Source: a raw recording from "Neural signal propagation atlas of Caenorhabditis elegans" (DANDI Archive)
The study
The authors activate single head neurons of C. elegans one at a time with light while imaging calcium across the head, to measure how activity passes between neurons and compare this with the anatomical wiring.

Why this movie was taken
It is one of many recordings (113 wild-type-background animals, up to 40 min each, a pulse about every 30 s) collected to build the atlas; it was not chosen for what it shows. Worm 93 is an immobilized, awake L4 larva, strain AML462, with nuclear GCaMP6s (brighter with more calcium) and the light-activated actuator GUR-3/PRDX-2 throughout its neurons. Left: fluorescence. Right: dF/F against the first 7 s, orange up, blue down, saturating at +/-100%, each frame averaged with the one before. Two-photon pulses were aimed at AIYR (7.3 to 7.8 s; 54% from left, 56% from top of each panel) and SAADL (39.3 to 39.8 s; 48%, 52%). A ring marks the aim from 3 s before a pulse, red during it. The clip runs 0 to 59 s, 2 volumes/s; each frame is a maximum projection of about 25 planes, so depth is lost. Motion and bleaching are uncorrected: movement gives paired orange and blue edges, and a flash only during a pulse can be artefact. Small spots are neuronal nuclei; much larger blobs are probably not neurons. Scale not recorded; the view may be rotated or mirrored.

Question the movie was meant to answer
Does calcium change in the targeted neuron or in other neurons after each pulse, and if so where, when and in which direction?

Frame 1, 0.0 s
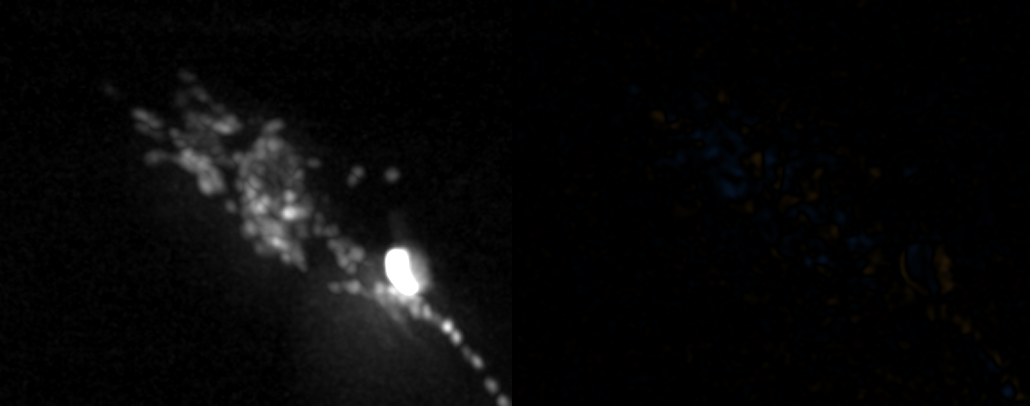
The head nervous system is at rest before stimulation, with ongoing calcium levels reported from each neuron's nucleus. Nuclei crowd into the head ganglia, and a single-file chain runs from the posterior end of the cluster, almost certainly the ventral nerve cord. That puts the nose toward the far end, where the front cluster is probably the anterior ganglion. The gap behind it would hold the nerve ring, whose wiring is invisible because GCaMP6s is nuclear.

C. elegans neurons mostly use graded voltage signals, passed on by synapses, gap junctions and released peptides. Depolarization admits calcium, which reaches the nucleus and brightens GCaMP6s over seconds. Light acting through GUR-3/PRDX-2 should depolarize AIYR first, an interneuron known to receive thermosensory and chemosensory input, then SAADL, a head interneuron that also contacts motor circuits. The test is whether either responds and which partners rise or fall.

No aiming ring is present yet. dF/F is near zero, as expected within its own reference window. Weak decreases in the anterior group could be spontaneous activity or slight movement. Paired edges around the saturated body near the start of the cord indicate movement; it is too large for a neuron, possibly a coelomocyte. Brightness differences between nuclei mix calcium, expression and overlap in depth, so they do not rank activity.

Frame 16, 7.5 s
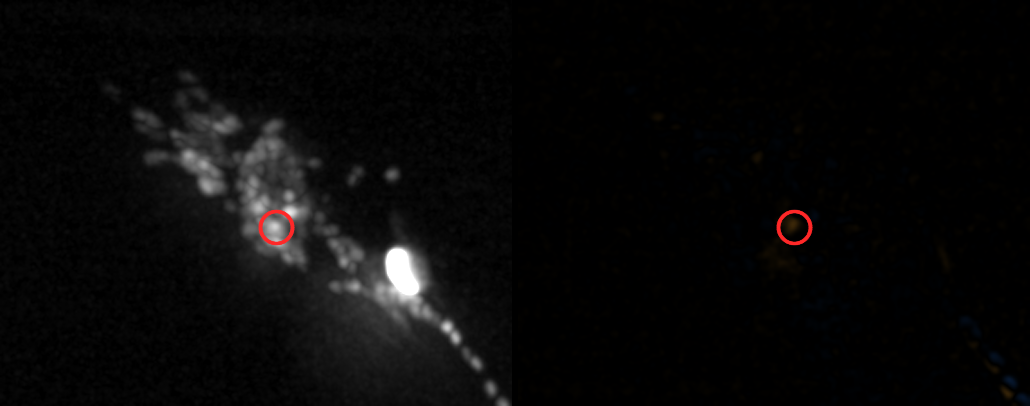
AIYR is now under the light pulse, and fluorescence jumps at the aim point, within the posterior head cluster. That site fits the ventral ganglion, where AIY cell bodies are known to lie. Light is thought to act through PRDX-2 and the receptor GUR-3 to depolarize the cell, so calcium would enter and then reach the nucleus. The jump looks weak only because it is averaged with the pre-pulse frame; fluorescence at the target rises by about half within this one volume. That is fast for calcium building up in a nucleus and for GCaMP6s, so light from the pulse itself is the likelier source. Persistence after the pulse is the test of a calcium response.

A fainter, diffuse rise lies just beside the target, too early and too close to call a partner's response. No distant neuron has changed clearly, and alternating edges along the nerve cord indicate slight movement.

Before the pulse, the head neurons showed only small, short-lived fluctuations. The initial anterior decreases vanished within a second, so movement now seems likelier than neural activity.

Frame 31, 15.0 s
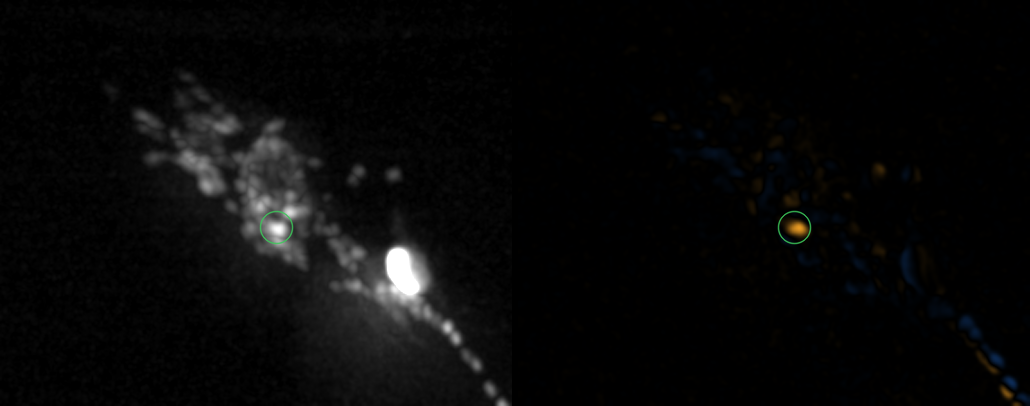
AIYR has probably responded to the light: nuclear GCaMP6s at the target is only faint at 9.0 s, clear by 10.0 s, and still high or climbing at 15.0 s, more than 7 s after the pulse ended. Pulse light cannot explain this persistence, and the rise is one compact, nucleus-sized spot without a matching decrease, unlike movement. The slow climb probably reflects continuing GUR-3/PRDX-2 signalling and calcium entry, plus spread into the nucleus and slow sensor kinetics. A neighbour stacked in depth cannot be excluded.

The glow during the pulse now looks more like direct pulse light: the diffuse patch beside the target had gone by 9.0 s, and the lasting rise is centred slightly more posteriorly.

No partner has responded convincingly. Small rises and falls now dot the head, including at an isolated nucleus posterior to the cluster, but paired edges at its neighbour, the large body and the cord show the animal has shifted. Any weak partner response would be hidden.

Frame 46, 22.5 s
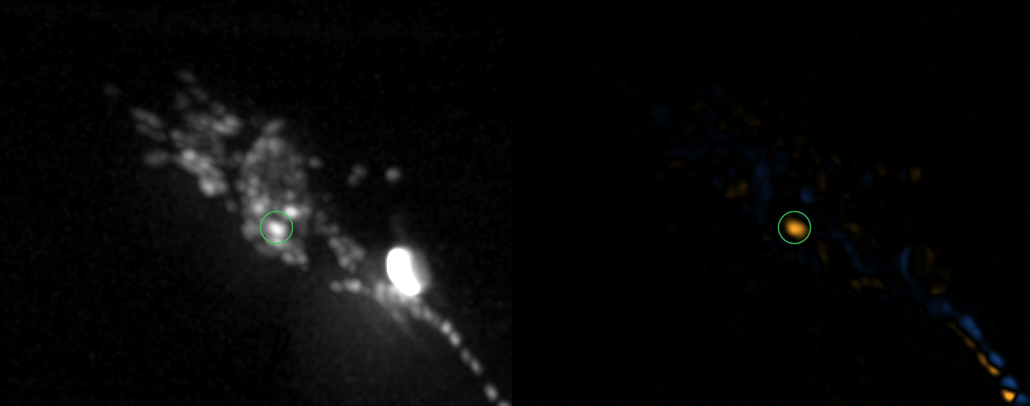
AIYR is holding its calcium high rather than recovering. GCaMP6s at the target rises a little further by about 16 s, then stays on a plateau to 22.5 s, some 15 s after the pulse, at roughly twice its resting brightness. The small dip at the end is no larger than the flicker between frames. Calcium entry and removal are therefore probably near balance. Lingering GUR-3/PRDX-2 signalling or a sustained depolarization of AIYR itself could maintain entry, while slow clearance from the nucleus would prolong the signal; nuclear GCaMP6s cannot separate these. In other work AIY stays active through whole forward runs and follows motor state even in immobilized animals [PMC8139836], so a sustained state is plausible.

No partner rises with AIYR, but one small nucleus close to it starts to dim. It loses about a quarter of its brightness between roughly 13 and 22 s while staying in place, which could be inhibition downstream of AIYR or an unrelated fall in calcium. The fall along the front edge of the posterior cluster has a rise beside it, and a row of nuclei near the start of the cord switches from decrease to increase while the cord shows paired edges, so movement explains both. The rise in the isolated posterior nucleus has weakened. Weak or silent transmission remains possible.

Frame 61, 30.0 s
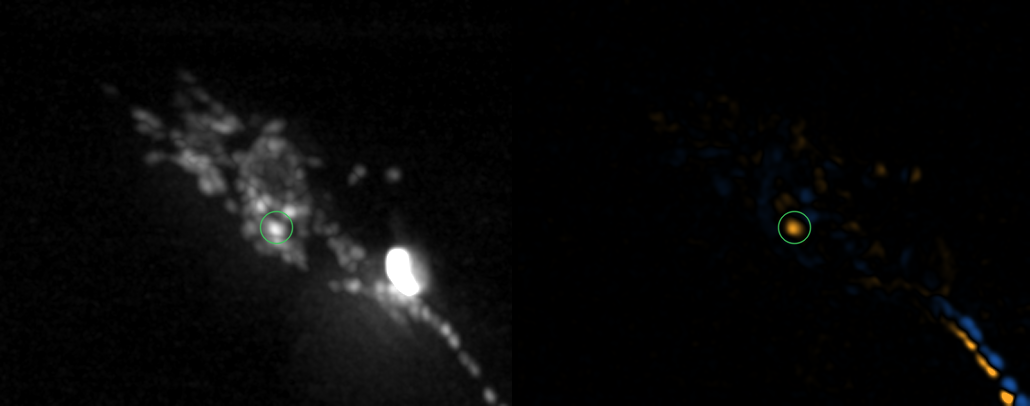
AIYR has probably begun to recover, though slowly. GCaMP6s at the target holds its plateau until about 25 s, then the rise shrinks and dims by 30 s, while remaining well above rest more than 22 s after the pulse. Calcium removal is therefore probably starting to outpace entry as GUR-3/PRDX-2 signalling or AIYR's own depolarization wanes. Because the head is still shifting, some of this modest loss could be movement or bleaching.

The small nucleus next to AIYR keeps dimming and is now about a third below its starting brightness. It fades in place, the fall deepens steadily, and almost no other nucleus in the head falls comparably, so general bleaching and displacement explain it poorly. Falling calcium is likelier, which makes this nucleus a candidate for inhibition by AIYR, directly or through other neurons. One nucleus after one pulse cannot separate that from a spontaneous decline, and no partner shows a rise. The isolated posterior nucleus keeps its rise, but a decrease along its flank points to displacement. The cord's paired edges strengthen, showing the animal drifting sideways there rather than motor neurons changing activity.

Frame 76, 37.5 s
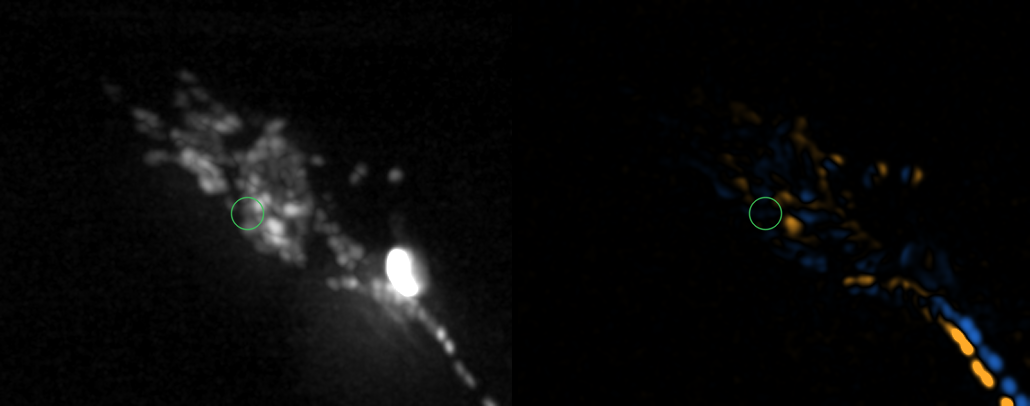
AIYR is still recovering slowly. Its GCaMP6s rise declines throughout this interval, from about two-thirds above rest at 30 s to under half at 36 s, and remains above rest at 37.5 s, some 30 s after the pulse. Calcium removal therefore exceeds entry, but only modestly. The slight rebrightening at 37.5 s coincides with a shift of the head, so it is not evidence of renewed activity.

That shift comes between 36 and 37.5 s, when paired rises and falls spread through the posterior cluster. The isolated posterior nuclei dim on their anterior flanks and brighten posteriorly, while the row near the cord's start and the cord are displaced in different directions. The awake animal is probably flexing, perhaps through muscle contraction, rather than sliding as a whole.

The small nucleus next to AIYR has dimmed further, to little more than half its starting brightness, and most of that fall came before the shift. Inhibition following AIYR's activation therefore stays possible, although the fall keeps deepening while AIYR's own calcium wanes, so a slow indirect effect or an independent decline would fit as well. SAADL is now targeted but unstimulated, and its site shows little change, so AIYR's remaining calcium, this dimming and the movement form the background for the next pulse.

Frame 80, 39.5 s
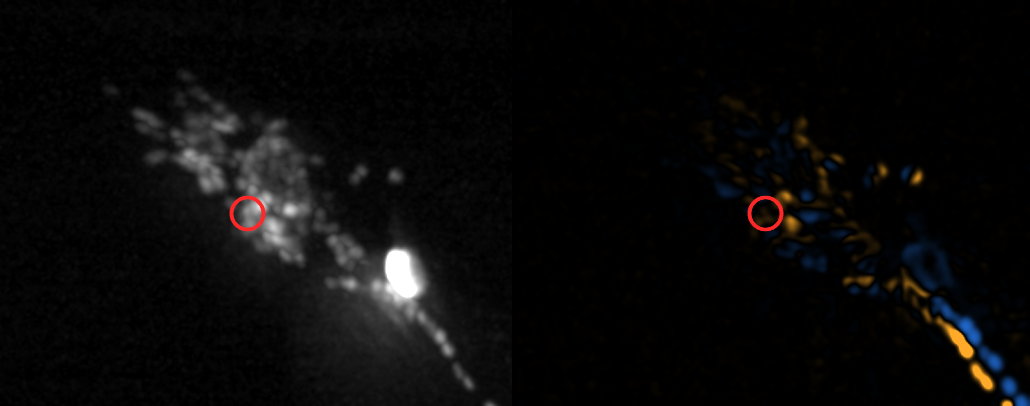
SAADL is now under the light pulse, and fluorescence at its site jumps, replacing a slight decrease that held until 39.0 s. If light is acting through GUR-3/PRDX-2, calcium entry has barely begun. The jump is large within this one volume and looks faint only because it is averaged with the frame before. It is diffuse and resembles the jump at AIYR that collapsed as soon as its pulse ended, so direct pulse light is the likelier source. Persistence and condensation into one nucleus would favour calcium.

AIYR stays above rest with little net change. A small spot between AIYR and SAADL had brightened by 38.5 s, before the pulse, so SAADL cannot have driven it; the displacement of a nucleus there is enough to explain it.

No partner response is evident. The decrease along the anterior group's rear edge had already deepened by 38.5 s, with the posture shift and before the pulse, so it is not a response to SAADL. The small nucleus next to AIYR remains dim. The isolated posterior nuclei and the cord keep their paired edges, showing that the animal has held its shifted posture rather than returning to rest position.

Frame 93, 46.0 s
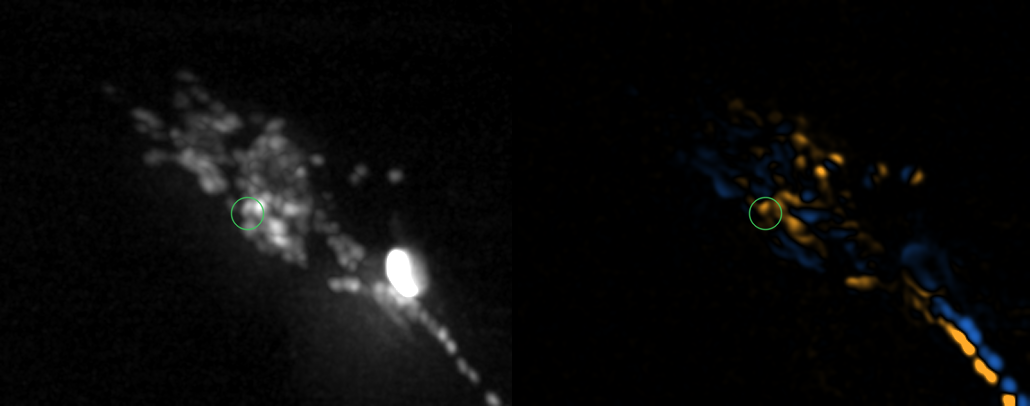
SAADL is probably responding, after several seconds. The jump during its pulse had given way to a slight decrease by 40.5 s, so that was probably direct pulse light. GCaMP6s within the target then rises from about 43 s and strengthens into a compact spot by 46.0 s, more than 6 s after the pulse. A slow start is compatible with GUR-3/PRDX-2 signalling: in other animals of this dataset, targeted neurons such as AVEL also began to brighten only 3 to 4 s after the pulse. The spot lies slightly off the aim, and a brighter nucleus at the edge of the target also rises, so which of them is SAADL is uncertain.

SAADL is not rising alone. A nucleus across the posterior cluster brightens at the same time, from about 43 s, and a second one beside it follows sharply between 45 and 46 s. The first starts too closely with SAADL to be clearly downstream; a shared input, a change of motor state or a spontaneous event could recruit both. The head begins to relax from its flexed posture at about the same moment and the flanking decreases change shape, but these spots brighten in place, so movement alone explains them poorly.

AIYR remains above rest and may be turning upward slightly. The small nucleus next to it is at its dimmest.

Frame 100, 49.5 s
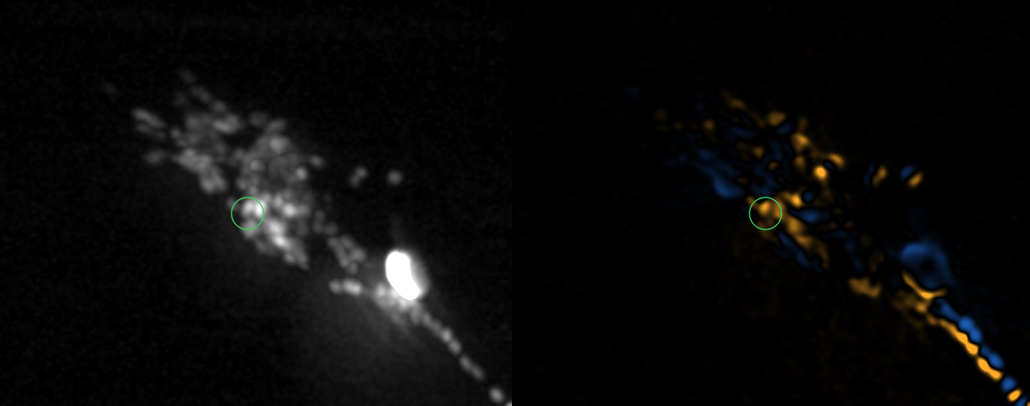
SAADL is keeping the calcium it gained. GCaMP6s at the target strengthens a little after 46.0 s, then holds to 49.5 s as a compact spot, about 10 s after the pulse. This persistence rules out pulse light and makes a real nuclear calcium rise more likely, whether driven by the actuator, by other neurons or by both.

The rise is now shared by a small group of neurons. Both nuclei across the posterior cluster stay bright, a nucleus between SAADL and AIYR climbs steadily, and a nucleus at the front of the posterior cluster begins to brighten. AIYR's own signal creeps up slightly, together with the nucleus just behind it. The small nucleus that had dimmed next to AIYR begins to recover, while nuclei at the rear of the anterior group dim further. Before the second pulse, AIYR was the only clear riser, so this looks like a coordinated change in network state. SAADL could have triggered it, but the near-simultaneous starts also fit shared input or a spontaneous switch of motor state; SAAD neurons are active during turns [PMC10617738], and AIY follows motor state [PMC8139836].

Tissue around the cord's start keeps shifting: the large body's decrease deepens opposite a strengthening rise along its cord-facing edge, and the neighbouring row of nuclei changes shape. Those changes probably reflect posture at least in part.

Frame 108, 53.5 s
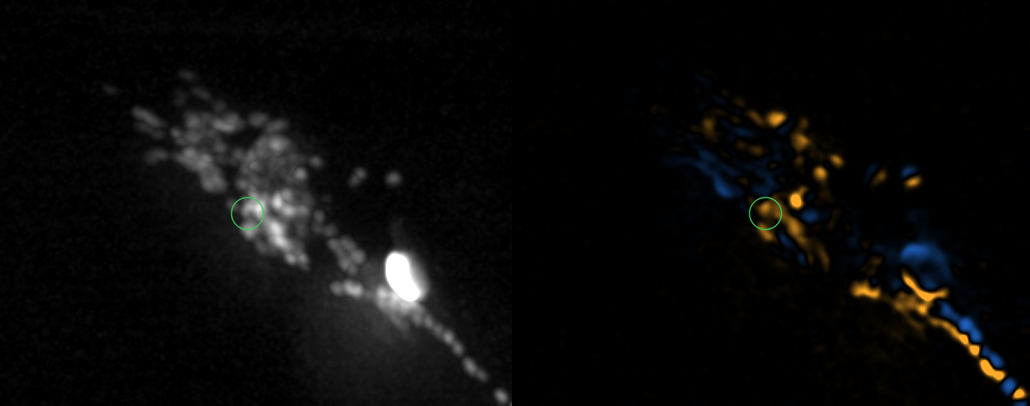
SAADL's calcium is on a plateau rather than clearly falling. GCaMP6s at the target is strong at about 51 s and a little softer by 53.5 s, 14 s after the pulse, but the difference is within the frame-to-frame flicker.

The group of active neurons is changing membership. Across the posterior cluster, the sharply rising nucleus drops between 50 and 51 s and stays lower but well above rest, and its neighbour, which had risen with SAADL, is fading. The nucleus between SAADL and AIYR, rising since about 44 s, climbs fastest now and is nearly three times its resting brightness by 53.5 s. It brightens in place, so displacement explains it poorly; it could be a delayed partner of SAADL or another member of a shared network event. A nucleus at the front of the posterior cluster also strengthens greatly from a very dim start. The small nucleus that dimmed after AIYR's pulse returns to its starting brightness, so its fall was reversible and not bleaching.

AIYR stays above rest, with the nucleus just behind it also raised. Rises grow along the cord's start and its neighbouring row of nuclei beside the large body's decrease, so the animal is probably still shifting there.

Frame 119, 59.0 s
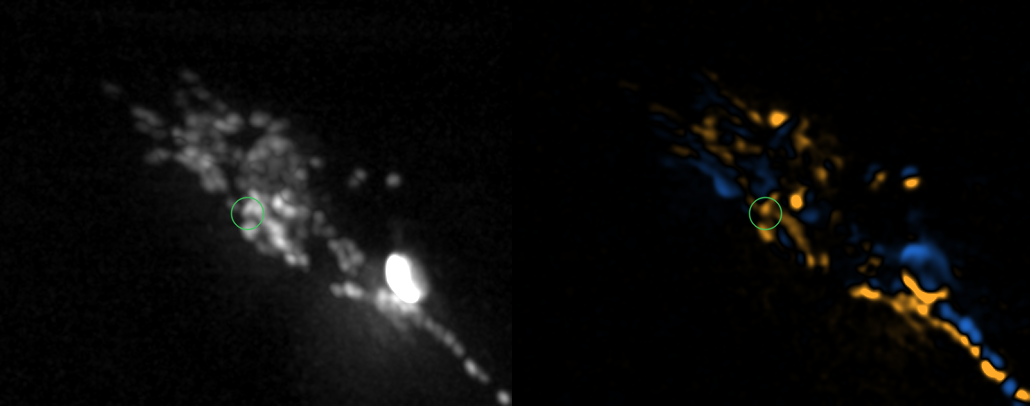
SAADL holds much of its calcium gain to the end, nearly 20 s after its pulse. GCaMP6s at the target is strongest around 54.5 to 55 s, weaker around 56 to 58 s, and still above rest at 59.0 s, so any recovery is slow and barely exceeds the flicker. AIYR's region also stays raised, but the signal is now a streak shared with the nucleus behind it, so its own recovery cannot be followed cleanly.

The nucleus between SAADL and AIYR stays strongly raised, near the display's ceiling, and so does the one at the front of the posterior cluster, making brief fluctuations unlikely. These are the strongest candidates for recruited neurons. Of the two across the cluster, the sharply rising one fluctuates but stays raised, while its neighbour has nearly returned to rest. Nuclei at the rear of the anterior group dim further. The anterior group gains alternating streaks at the end, a sign of renewed movement.

Overall, AIYR's response is convincing, and SAADL's is probable, with a delay that the actuator's slow signalling could explain. A neighbour's dimming after the first pulse and the recruitment of several neurons after the second are real candidates for network effects, but one trial each cannot show that the pulses caused them. Repeated pulses with motion-corrected tracking would be needed to test it.

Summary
Light acting through GUR-3/PRDX-2 should depolarize the targeted neuron. Calcium then enters, reaches the nucleus and brightens GCaMP6s, while synapses, gap junctions or peptides may carry the signal onward. AIYR was pulsed at 7.3 to 7.8 s. After a one-volume flash of pulse light, its calcium was clearly up by 10 s, held a plateau from about 16 to 25 s at roughly twice rest, then declined steadily to under half that rise by 38 s. One small nucleus next to AIYR dimmed progressively from about 13 s to about half its brightness by 43 s, then recovered by 54 s. From 36 to 37.5 s the awake animal shifted, probably by flexing; from about 43 s the posterior cluster drifted back while tissue around the cord's start moved further. SAADL was pulsed at 39.3 to 39.8 s. The flash vanished by 40.5 s; calcium probably rose from about 43 s, was high from 47 to 55 s and remained raised at 59 s. From 43 s on, several other nuclei brightened too, first across the posterior cluster, then between SAADL and AIYR and at the cluster's front, while nuclei at the rear of the anterior group dimmed.

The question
Partly. AIYR's calcium rose after its pulse: a compact, unpaired rise that outlasted the light (10 to 30 s, clearest at 16 to 25 s). No partner rose with it; one neighbouring nucleus fell (about 13 to 43 s) and is a candidate for inhibition. SAADL probably rose too (43 to 59 s). Its delay of about 4 s is not unusual, since targeted neurons in other animals of this dataset also began rising after 3 to 4 s, but which nucleus at the aim is SAADL is uncertain. After its pulse, candidate increases are two nuclei across the cluster (from 43 and 45 s), one between SAADL and AIYR (from about 44 s, strong from 50 s) and one at the cluster's front (from about 46 s, strong from 50 s); the rear of the anterior group is a candidate decrease, although part of its edge darkened with the posture shift before the pulse. Most brighten in place, so movement alone explains them poorly, but near-simultaneous starts allow shared input or spontaneous activity. Transmission is not established.

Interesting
1. AIYR stays raised for tens of seconds after a half-second pulse. Either actuator signalling lingers or AIYR sustains its own depolarization; slow nuclear clearance may add to it. AIY is known to stay active through whole forward runs [PMC8139836]. I am confident of the persistence, not the cause. Voltage or cytoplasmic calcium imaging, with varied pulse lengths, could separate these.

2. The small nucleus next to AIYR dims as AIYR stays active and returns to its starting brightness late in the movie. Its recovery argues against bleaching, and it fades in place. Inhibition by AIYR, direct or indirect, is possible, but it kept dimming as AIYR waned. Confidence in the dimming is fairly high, in the cause low. Identifying the cell and repeating AIYR and sham pulses would test it.

3. After the second pulse a group of neurons brightens within a few seconds while part of the anterior group dims, as the head begins to relax from its flexed posture. This could be SAADL driving its partners, or a switch of motor state that also recruits SAADL: SAAD neurons are active during turns [PMC10617738], and AIY follows motor state even in immobilized animals [PMC8139836]. Which of these is a guess. Tracking posture and calcium together with SAADL pulses, sham pulses and none would test it.

